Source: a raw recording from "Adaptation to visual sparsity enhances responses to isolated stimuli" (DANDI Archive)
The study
The authors image genetically targeted neurons of the fly's motion-vision pathways while light and dark patterns are shown, and ask whether and how these neurons adapt to stimulus sparsity, that is, whether contrast changes are rare and isolated or dense.

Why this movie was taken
It is one of many recordings, across several cell types, made to compare responses to different stimulus statistics; it was not chosen for what it shows and may be uneventful. A living, head-fixed female fly, 2-7 days old, is imaged in one optic lobe plane. A subset of direction-selective T4/T5 neurons, labelled by SPARC (nSyb-PhiC31; R59E08 SPARC-D-GC6f; R42F06), expresses GCaMP6f (brighter = more calcium). Top: fluorescence. Bottom: difference from each pixel's median in this clip (grey none, white brighter, black dimmer). The clip is one minute, starting 6.8 min into a 17 min recording: 195 frames, each averaging 4 raw frames, about 0.31 s apart at the stated 13 frames/s (the file also carries a conflicting rate of 3). Which stimuli were shown, and when, is not recorded; nor is the scale. Images are background-subtracted and smoothed, with fixed contrast. Speckle is photon noise; paired black and white edges may be tissue motion; faint stripes may be stray stimulus light.

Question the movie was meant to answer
Do the labelled neurons change their calcium during visual stimulation, and if so where, when and in which direction?

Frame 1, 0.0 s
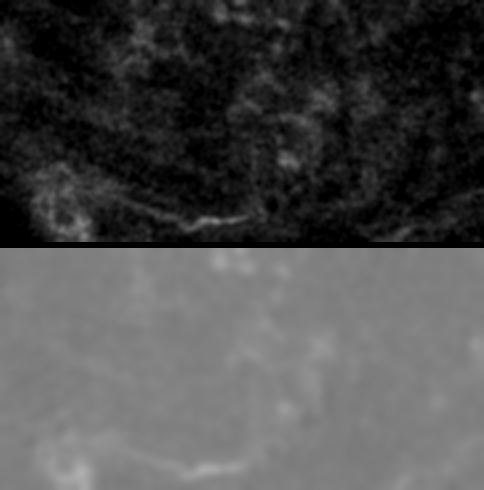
T4 and T5 cells are the fly's first direction-selective motion neurons. From other work, T4 dendrites in the innermost medulla compare inputs about brightening edges at neighbouring points in space, while T5 dendrites in the first lobula layer do this for darkening edges. Both send axons to the lobula plate, where four layers each receive one preferred direction [PMC5582866]. Depolarization opens voltage-gated calcium channels, and GCaMP6f reports the calcium rise, with decay lasting some hundreds of milliseconds. SPARC labels only a random subset, so single neurites can stand out. The experiment asks whether rare and dense contrast changes drive these cells differently.

Here the labelled cells are dim overall, with one thin, kinked neurite, probably an axon or cell-body fibre, carrying the strongest signal. It leads toward a mottled cluster with darker centres. T4/T5 cell bodies sit behind the lobula plate, while their dendrites lie across the chiasm that these fibres cross [PMC6797552], so the cluster could be dendritic neuropil or somata whose nuclei exclude the indicator. Scattered patches are probably arbors or terminals.

The neurite, the cluster and several patches are all brighter than their median for this minute, without obvious dark partners that would suggest sideways motion. Calcium may therefore be raised at the start, for instance after an earlier stimulus. So widespread an excess could equally reflect later bleaching or a focus shift, which one frame cannot separate.

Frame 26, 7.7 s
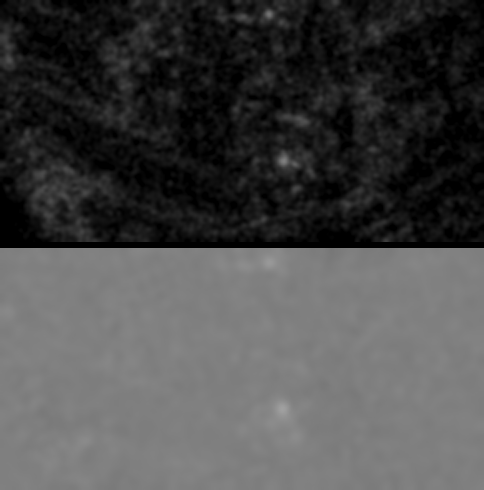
The labelled cells do not share one calcium time course at first, then nearly all of them brighten together for a moment. The kinked neurite halves between 0.3 and 0.6 s and is close to its median by 2.5 s, a pace compatible with GCaMP6f decay after calcium entry stops and pumps clear the ion. The mottled cluster fades over the same time. A central punctum, probably a terminal or dendritic tuft, is bright at 0.6–1.2 s, dim by 1.8 s, and strongest near 6.5 s. A row of puncta along one border peaks at 0.9 s, sinks by 2.5 s and then returns twice more weakly.

At 4.3–4.6 s the central site, an arbor-like patch, the cluster with its fibres and a far-margin punctum all rise within about 0.3 s, and most fall back by 4.9 s. A whole-field luminance change could drive all these cells at once. Static texture is also briefly altered and the loss is faster than at other sites, so a small movement through the focal plane is at least as likely.

Recovery at separate sites argues against bleaching as the main cause. Their staggering could reflect T4/T5 cells with different receptive fields or preferred directions, a guess without stimulus timing. By 7.7 s most of the field is near its median, with the central site still elevated.

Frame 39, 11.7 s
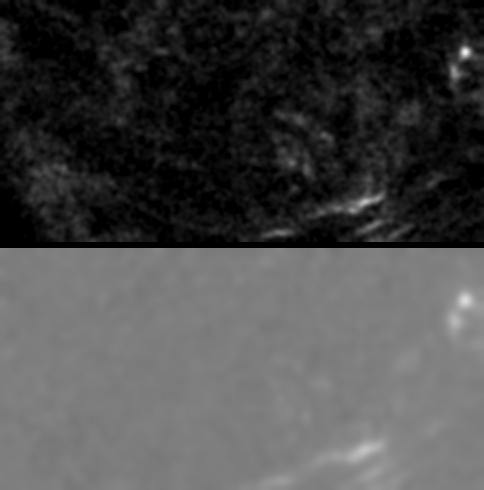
A separate group of T4/T5 neurites abruptly takes up calcium after a quiet spell. The central site stays raised until 8.9 s and is near its median by 9.8 s, and almost nothing responds through 11.1 s, apart from a faint hint in one fibre. By 11.7 s several roughly parallel fibres, probably axons or cell-body fibres, and two puncta farther out, possibly terminals or dendritic tufts, are far above their median.

The puncta rise almost wholly within 0.3 s, which fits depolarization opening voltage-gated calcium channels. The fibres were faintly visible beforehand and brighten without dark partners, while the mottled cluster hardly changes, so sideways motion or a whole-field focus shift is unlikely; a local tilt remains possible.

Neighbouring columns carry neighbouring points in visual space, so a moving edge could recruit such a group together. That is a guess, as is whether fibres and puncta belong to the same cells.

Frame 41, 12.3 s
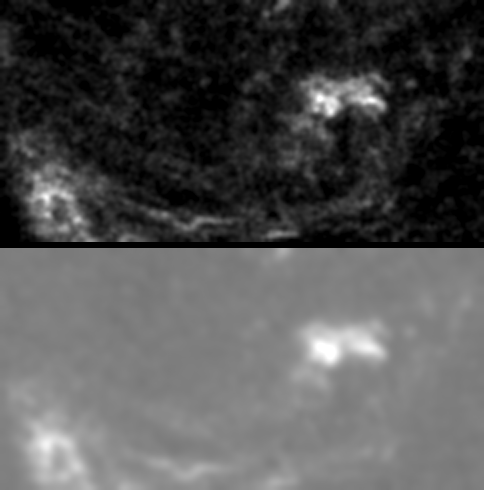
Calcium activity now passes across the T4/T5 group in order, so different neurites are recruited within about 0.3 s of one another. The outer puncta and outermost parallel fibres lead at 11.7 s. At 12.0 s a broad patch nearer the centre, probably an arbor, lights up with the next fibre along. By 12.3 s that patch is stronger still and its peak has moved inward, while the kinked neurite and mottled cluster at its end rise, and the early puncta and fibres fall close to their median.

Conduction along one neurite takes milliseconds, so these delays more likely reflect separate cells driven in turn. A moving edge crossing retinotopic columns would do this, but stimulus timing is unknown. The lack of dark partners argues against sideways motion.

The cluster rises nearly all at once, within 0.3 s, together with the neurite leading from it. Somatic calcium is usually weaker and slower, so the cluster is probably dendritic neuropil sending axons to the arbor's side, with the dark centres being gaps among branches.

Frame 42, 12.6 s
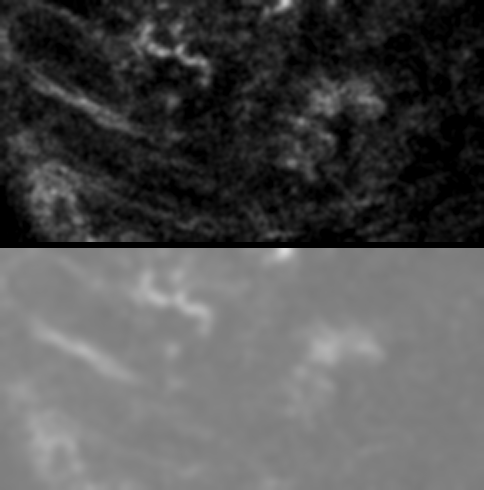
The calcium wave moves on to yet another set of T4/T5 neurites while the cells active just before recover. A straight bundle of at least two fibres, probably axons or cell-body fibres, lights along its visible length within 0.3 s, together with a kinked, branching process, probably a terminal or dendritic tuft, and a small punctum between them. Meanwhile the arbor, the mottled cluster and its kinked neurite lose much of their excess. The arbor's drop is fast but plausible for GCaMP6f once calcium entry stops, and its more central part fades less, so its activity still leans inward.

Whether bundle and branched process share cells is unclear, but the handover extends the sequence and fits an edge crossing successive receptive fields.

The cluster and neurite keep their positions, arguing against a large sideways shift. A focus change could still swap structures, and absent dark partners exclude it less well than I implied, because resting cells are too dim to darken visibly.

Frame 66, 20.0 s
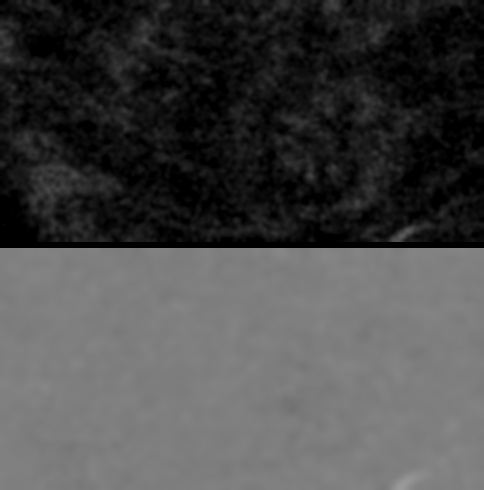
The T4/T5 group falls back toward rest after the calcium wave, leaving one small site that keeps responding on its own. The straight bundle and branched process are near their median by 13.8 s, and the arbor and mottled cluster have lost almost all their excess. Within 1.2 s the indicator has largely recovered, so calcium entry probably stopped early rather than being sustained.

A branched patch beside the arbor stays raised to about 14.5 s, is near its median at 15.1 s, and then responds twice more, peaking at 16.0 and 17.2 s before ending by 18 s. It is a neighbour of the earlier central punctum rather than the same site, since that punctum barely changes during these two responses. The mottled cluster keeps its place and dim texture, so this recurrence is unlikely to be a whole-field focus change. Repeated local drive or spontaneous activity could explain it; stimulus timing is unknown.

The central punctum meanwhile sits somewhat below its median from about 18 s. Because it was active so often, this is probably its resting level rather than inhibition. At 20.0 s one curved fibre at the opposite edge from the cluster brightens slightly and alone.

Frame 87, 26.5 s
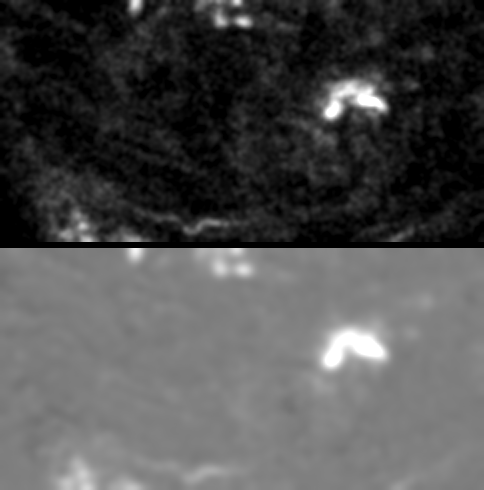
The T4/T5 group leaves its quiet spell through weak local transients, then repeats the earlier wave in the same order but several times more slowly. Puncta beside the central site are raised from 20.6 s and lost by 23.4 s. A hooked process at the margin away from the cluster then lights up at 23.1–23.7 s, a fibre with a flared end follows at 24.0–24.6 s, and a compact looped arbor nearer the centre at 25.5 s. By 26.5 s the arched process beside it, at the place of the arbor that dominated the 12.3 s wave, is brightest, and the kinked neurite is joining with the lowest part of the mottled cluster.

From the far margin to the arch this takes about 3 s, against 0.6 s at 11.7–12.3 s. Neighbouring cells reached in turn by an edge moving more slowly in the same direction would give this pattern, although stimulus timing is unknown. A border row of puncta rises out of step at 24.6–26.5 s, so not every active site belongs to the sweep.

Texture is briefly disturbed around 23.4–23.7 s, so small movement may add to single frames, but it would not light structures in this spatial order.

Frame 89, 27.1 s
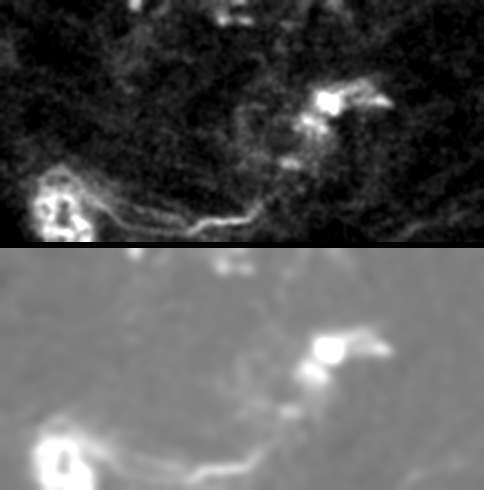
Calcium activity in the T4/T5 group is being handed on rather than staying in one arbor. The outer limb of the arch weakens from 26.8 s while its inner limb peaks. Patches beyond that limb rise in turn toward the kinked neurite, first the nearest and then a smaller one. Such a shift within the arch suggests it contains arbors of several cells, driven successively as their receptive fields are reached, perhaps by a moving edge.

The kinked neurite and mottled cluster climb together over 0.6 s, and by 27.1 s at least two fibres run from the cluster to converge on the neurite. The cluster, the neurite and the inner arch are thus active together, as expected if dendrites in the cluster drive axons that end in or near the arch. The ring-like signal around dark centres could still come from cytoplasm around nuclei, but so fast and strong a rise fits dendrites better.

The neurite's kink holds its place, so the second fibre more probably belongs to another cell joining in than to a focus change.

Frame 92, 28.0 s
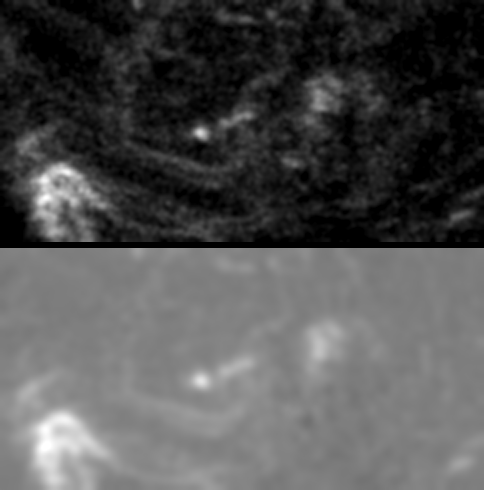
The arch's arbors recover while activity moves on toward the cluster side, and the dendrites appear to shift along with the terminals. The outer limb fades first, the inner limb is much weaker by 28.0 s, and the small patch nearer the neurite peaks later, at 27.4 s, before nearly returning to its median. A faint mesh beyond them rises at 27.4 s, then a punctum and short process, probably a terminal or fine dendrite, stand out from 27.7 s. Successive receptive fields being reached would explain this order, with calcium clearance setting each site's decay, but stimulus timing is unknown.

Within the mottled cluster the excess is not static. Its lowest part led at 26.5–26.8 s, the whole body peaked at 27.4–27.7 s, and by 28.0 s the upper rim is strongest and a new patch has lit beyond it. As the kinked neurite dims, parallel fibres next in the row emerge. Such a progression along a strip, with one fibre after another joining it to the terminals, is what retinotopic T4/T5 dendrites and their axons would give, and it argues against a cluster of somata. A focus change alone would not be expected to follow this order, though it may sharpen some fibres.

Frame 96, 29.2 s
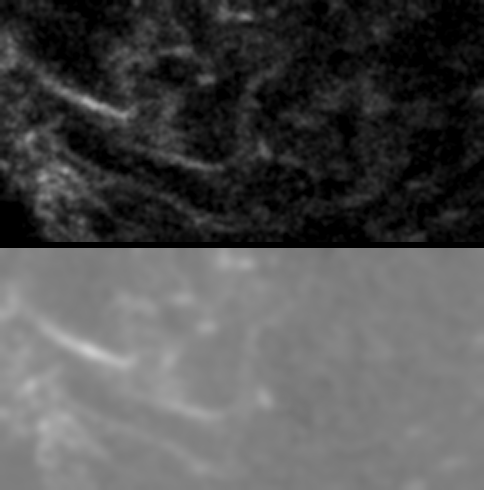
The T4/T5 group carries its ordered response to the next cells at both ends of the fibres. The patch remaining in the arch is nearly gone by 28.6 s, and the punctum with its short process follows over about 0.6 s. The mottled cluster halves within about 0.6 s of its peak, as fast as the neurites, as expected once calcium entry stops and pumps clear the ion.

At 28.3 s the cluster's rim tapers into a thin fibre leading away, which fits dendrites funnelling into axons. The neighbouring patch beyond the rim peaks at 28.6 s as the cluster declines, and two parallel fibres next in the row strengthen through 28.6–28.9 s. By 29.2 s a fibre farther along still brightens sharply along its length within 0.3 s, with weak nearby patches that may be its arbors.

Each step moves the activity one place farther from the cluster, so these fibres are more probably further cells being recruited than old ones drifting into focus. Parallel, uncrossed T4/T5 axons would keep dendrites and terminals in the same retinotopic order [PMC6797552]. A steadily moving edge remains the likely but unproven cause.

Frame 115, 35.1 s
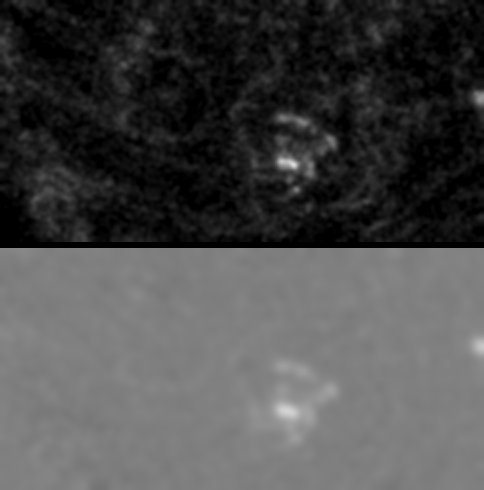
The T4/T5 group completes its ordered handover in one strong response, then starts a slower, local one. An arbor near the recruited fibre lights up at 29.5 s and is most active at 30.5–30.8 s, while the fibre has become a bundle of at least two, ending in a small branched tuft. This is the end of the field opposite to where the bout began at 23 s, so the whole passage took about 8 s. The arbor breaks into weaker puncta by 31.1 s and is nearly at its median by 32.0 s, with the bundle fading alongside, as expected once calcium entry stops.

The central punctum, the site active at 6.5 s, appears faintly at 30.5 s, creeps up, and then doubles in one step between 33.8 and 34.2 s, when curved branches around it also light. They persist at 35.1 s. The early creep is slower than GCaMP6f responds, so weak sustained or repeated input probably preceded a stronger drive that reached the surrounding branches. A far-margin punctum, active at 30.2 s, lapses at 32.0 s, returns at 32.6 s and then holds, so it is controlled separately. The mottled cluster stays in place near its median, arguing against a large focus shift.

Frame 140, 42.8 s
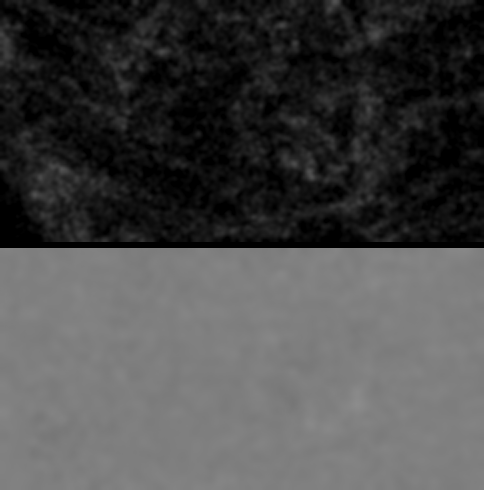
The T4/T5 group returns to rest, and its two active sites recover at different rates. The central arbor loses most of its excess between 35.1 and 36.3 s, which fits GCaMP6f decay once calcium entry falls. The same branches then stay faintly raised through about 38.8 s, with a weak, slightly displaced patch at 40.3 s, and are near their median by 41.5 s. That tail outlasts the indicator's usual decay, so weak residual input or slow calcium clearance is possible, though it is close to the noise and small focus drift could shift which branches show.

The far-edge punctum stays clearly raised through 37.5 s and is lost by 38.8 s. Because it outlasts the arbor's main response, the two are probably controlled separately, perhaps in different cells.

By 42.8 s almost nothing exceeds its median, while the mottled cluster keeps its place. The stimulus may have paused or may not drive these cells; its timing is unknown.

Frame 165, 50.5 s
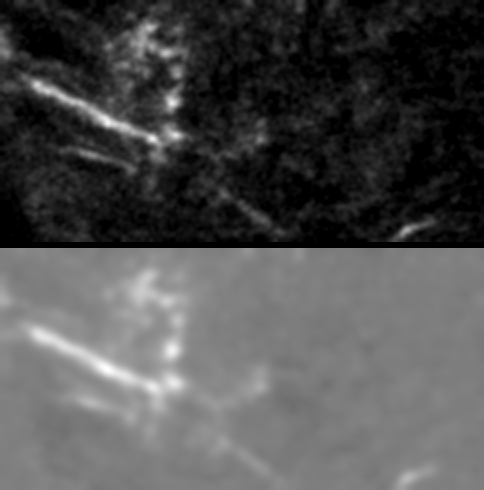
The T4/T5 group stays near rest until about 46.5–46.8 s, when the branched patch near the centre flickers faintly, then several neurites and their arbors respond strongly in sequence. A hooked process lights alone at 47.4 s, peaks at 48.0–48.3 s and spreads into a fan of fine branches. By 49.2 s bright beads fill the same area and a fibre runs into them, while a branched process and a thin fibre appear nearer the mottled cluster. By 50.5 s those beads have largely faded and activity lies in the next fibre in the row: a strong straight fibre ends at a beaded column, with weaker fibres beyond.

Fibres meeting beads look like axons entering terminals with synaptic swellings, where calcium entry would drive transmitter release. The bout begins close to where the slow bout of 23–31 s ended and moves the opposite way, so the cells are being reached in reverse order. An edge moving in the opposite direction would do this, but stimulus timing is unknown.

A short fibre near the far margin brightens weakly; it has flickered on its own before and says little about the order. The mottled cluster has not yet responded.

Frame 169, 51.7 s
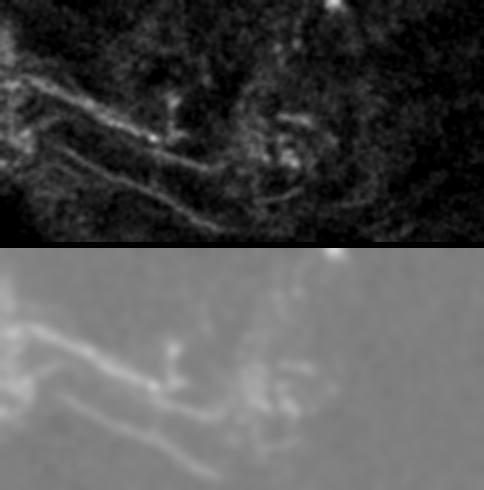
The T4/T5 group hands its response to further cells while the first neurites recover. The outer beads fade by 51.1 s, whereas the two nearest the straight fibre hold until 50.8 s and then decline with it, as expected once calcium entry falls. A compact arbor beyond them, away from the cluster, peaks at 51.1 s and weakens by 51.4 s; dimmer mesh and puncta lie farther on by 51.7 s, including the central punctum.

On the dendrite side, patches where the fibres begin rise over the same second, first those at the start of the straight fibre and then, by 51.7 s, one closer to the mottled cluster. Dendrites and terminals are thus shifting together along two retinotopic maps, so one moving edge could account for both. A lone punctum at the far margin rises too and lies outside this order.

From 51.4 s a thin strand emerges past the beads toward the mesh, so the straight fibre probably belongs to a bundle, with one neurite continuing. Its delay suggests another cell rather than slow conduction. A long parallel fibre, next in the row, sharpens at 51.7 s together with the patch at its start, so it is probably a further cell being recruited.

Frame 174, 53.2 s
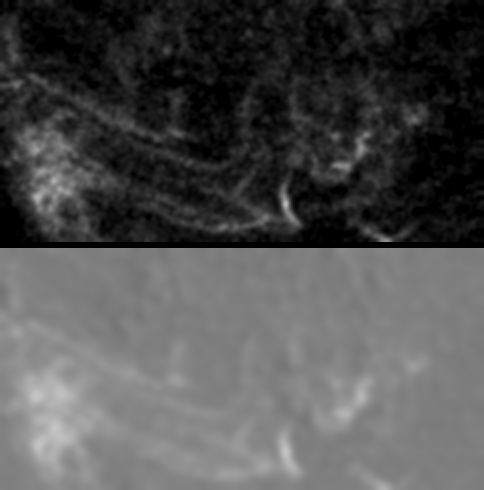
The T4/T5 group carries its response onward at both ends of its fibres together. By 52.0 s the mesh becomes a convoluted arbor that peaks over about 0.6 s. Its inner branches then fade while activity shifts away from the cluster, leaving an outer limb and a new faint patch beyond by 53.2 s. The long parallel fibre, a patch where it begins and a small arbor it seems to bend up toward all strengthen by 52.0 s, so they probably belong to the same cells, perhaps dendrites joined by an axon to terminals.

On the cluster side the excess moves likewise: the patch at the fibre's start peaks at 52.0 s, and a broad mottled area including the cluster rises from 52.6 s. Dendrites and terminals are both arranged retinotopically, so one moving edge could shift activity at both ends, and the cluster's turn in this order further favours neuropil over somata. Stimulus timing remains unknown.

A short curved process brightens from 52.9 s, probably another cell recruited, though a small focus shift may add some of the faint fibres around it.

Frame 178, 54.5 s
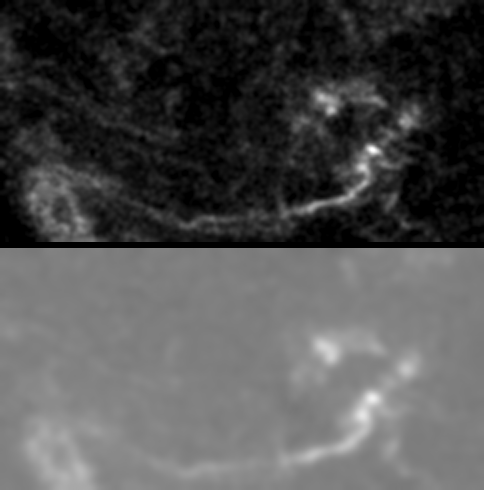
The T4/T5 group continues its passage toward the far margin and recruits further cells, including one neurite now active along much of its length. As the convoluted arbor's outer limb collapses by 53.5 s, the faint patch beyond it builds to a peak around 54.2 s. Beads then light progressively back from that patch toward a fibre, which appears at 54.2 s and is strong by 54.5 s, when the patch is already fading. This resembles an axon entering a beaded terminal, but the opposing rise and decay suggest at least two cells, so the order is locally mixed. A separate arbor, at the place of the arch that dominated at 26.5–27.1 s, brightens over the same 0.6 s, though much more weakly than then.

On the dendrite side, the mottled cluster peaks at 53.5 s, later than the patches next to it, and by 54.5 s its excess has contracted to a weakening ring at its lowest end. The strip has therefore been crossed in the reverse of the 26.5–29.2 s order. The short curved process and earlier parallel fibres fade as the new fibre appears, as expected when successive cells respond and clear calcium; stimulus drive remains a guess.

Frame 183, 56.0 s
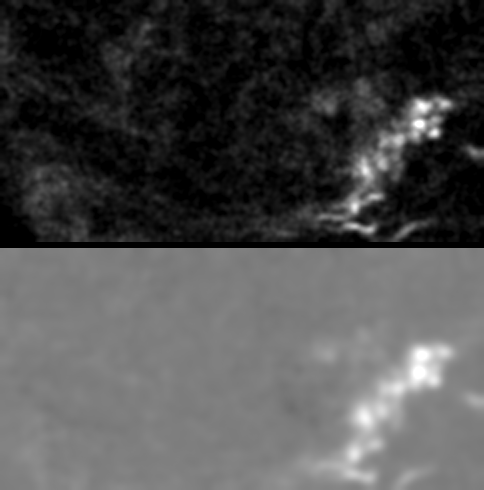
The T4/T5 group now concentrates its calcium in a chain of beads, probably synaptic swellings of several axon terminals, and activity moves outward along it. At 54.8 s one bead dominates where the fibre enters and the outer patch is weak; by 55.1 s a second fibre runs beside the first and beads multiply beyond them. The chain lengthens by 55.7 s, and at 56.0 s its outermost beads are strongest while the inner ones weaken.

More than one axon seems to feed the chain, and conduction is too fast for such delays, so successive neighbouring cells probably respond. The chain runs alongside the arch but barely responded in the bouts at 12 and 23–31 s, at a fifth or less of its present strength, whereas the arch is now the weaker one. Neighbouring terminals that prefer opposite orders are what direction-tuned T4/T5 subtypes ending in adjacent lobula plate layers would give [PMC5582866]. The layers themselves are not labelled, and an edge moving the other way remains a guess.

The mottled cluster and the arch decay toward their medians, as expected once calcium entry falls. Short curved segments appear near the fading long fibre, where a small focus shift may contribute.

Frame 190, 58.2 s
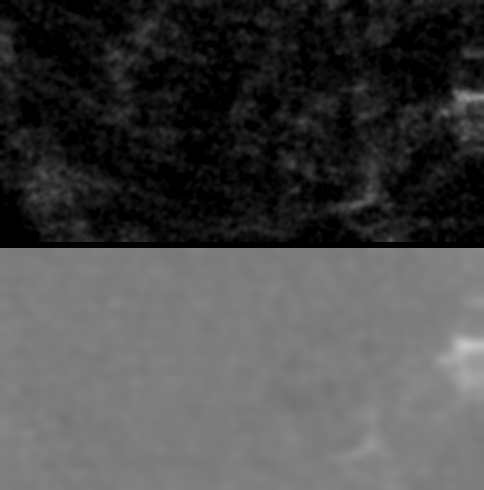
The T4/T5 group completes its outward handover as the bead chain recovers from its inner end. The inner beads fade first, by 56.6 s, while the outermost group is still strong; by 57.2 s that group has broken into weaker patches and the peak lies farther out, reaching the edge of the imaged plane by 57.8 s. Successive neighbouring terminals responding and then clearing calcium would give this order, which supports the outward reading at 56.0 s. A moving edge is still a guess, and activity may continue out of view.

As the beads dim, one fibre stands out, bending sharply into the chain's path, so it is probably an axon turning toward its terminal. It stays raised through 57.8 s and is faint by 58.2 s, declining roughly with the outermost patch; they may share a cell, but no link is visible.

The lower curved segments and a far-margin process are largely lost by 57.2 s, through calcium decay or a focus shift. The mottled cluster stays near its median.

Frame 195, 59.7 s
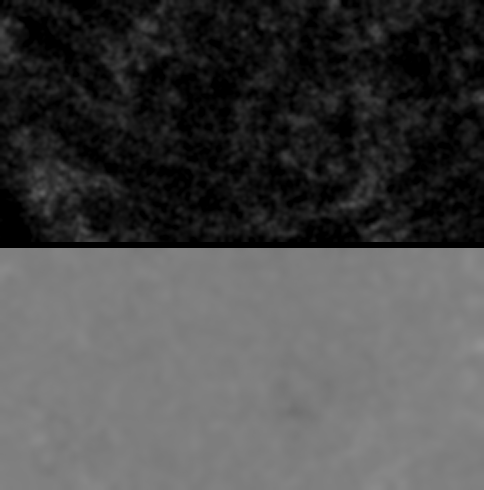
The T4/T5 group lets its last response run down, and no further cells are clearly recruited beyond the bead chain within view. The outermost patch holds to 58.5 s, shrinks to one small punctum by 59.4 s and is almost at its median by 59.7 s. That pace fits GCaMP6f decay once calcium entry has largely stopped, and the surviving punctum may be a single swelling that clears last.

The bent axon sharpens again at 58.5 s before fading through 59.4 s, so its dimness at 58.2 s was not simply the end of its response, as I implied. A short fibre beside it appears at that same moment and is lost by 59.4 s. A small focus shift could sharpen both together, although brief renewed input is possible.

A faint central area sits slightly below its median, too weakly to claim inhibition. The minute ends as earlier bouts did, near rest, with the mottled cluster in place; whether the stimulus stopped or moved on is unknown.

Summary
T4 and T5 cells compare brightness changes at neighbouring points in space and send direction-tuned signals to the lobula plate; here GCaMP6f reports their calcium. The sparse labelled cells were mostly near rest, interrupted by three ordered bouts. At 11.7–12.6 s activity crossed the terminals from the far margin toward the cluster side in about 1 s. At 23–31 s it took the same course through many of the same sites, including an arched arbor, in about 8 s. From 47.4 to 58 s it ran the opposite way in about 10 s, mainly through other terminals: beads, a convoluted arbor and a bead chain beside the arch. In both slow bouts a second front moved along a strip containing the mottled cluster, with parallel fibres between strip and terminals lighting in turn. The strip is therefore probably dendritic neuropil and the fibres axons. Most sites lost half their excess within about 0.6–0.9 s, which fits calcium clearance. A brief field-wide brightening at 4.3–4.6 s may be movement. Two neighbouring central sites were active alone between bouts.

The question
This movie answers it largely. The labelled neurons clearly change their calcium, almost entirely upward, in dendrites, fibres and terminals. The near-silent frames at 11.1, 20.0, 42.8 and 59.7 s contrast with 11.7–12.6, 26.5–30.2 and 49.2–57.8 s. Dips below median, mainly at the central punctum, look like its resting level, and dim cells leave little room to detect inhibition. The order along two matched maps, at a fairly steady pace and in both directions, strongly suggests edges crossing the visual field. Two other flies with the same label, both imaged from the start of their recordings, had bouts at matching times (about 11–12, 23–25, 33–34 and 46–48 s), which also points to stimulus drive. Stimulus timing is not recorded here, so drive is inferred. Which cells are T4 or T5, and any adaptation to sparsity, cannot be told.

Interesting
1. Opposite passages used different terminals. The bead chain responded at 54–57 s but at a fifth or less of that strength at 12 and 23–31 s, while the arch did the reverse. Subtypes tuned to opposite directions end in separate lobula plate layers [PMC5582866], which would explain the parallel strips, and another fly with this label showed a similar split. I am fairly sure of the split, moderately of the layers; layer markers and aligned stimulus records would test it.

2. The first two passages shared an order but differed several-fold in speed, and the slower one gave the stronger peaks in the arch. Edge speed, contrast or preceding activity could each explain this. My confidence in the difference is high, in any cause low; repeated edges at set speeds would help.

3. Two central neighbours behaved independently: a punctum (6.5 s, and 30.5–37 s with a step at 34.2 s) and a branched patch (16.0 and 17.2 s). Local static features, spontaneous activity or slow clearance are possible. I am fairly sure they are separate sites; recording in darkness with volumetric imaging would help.

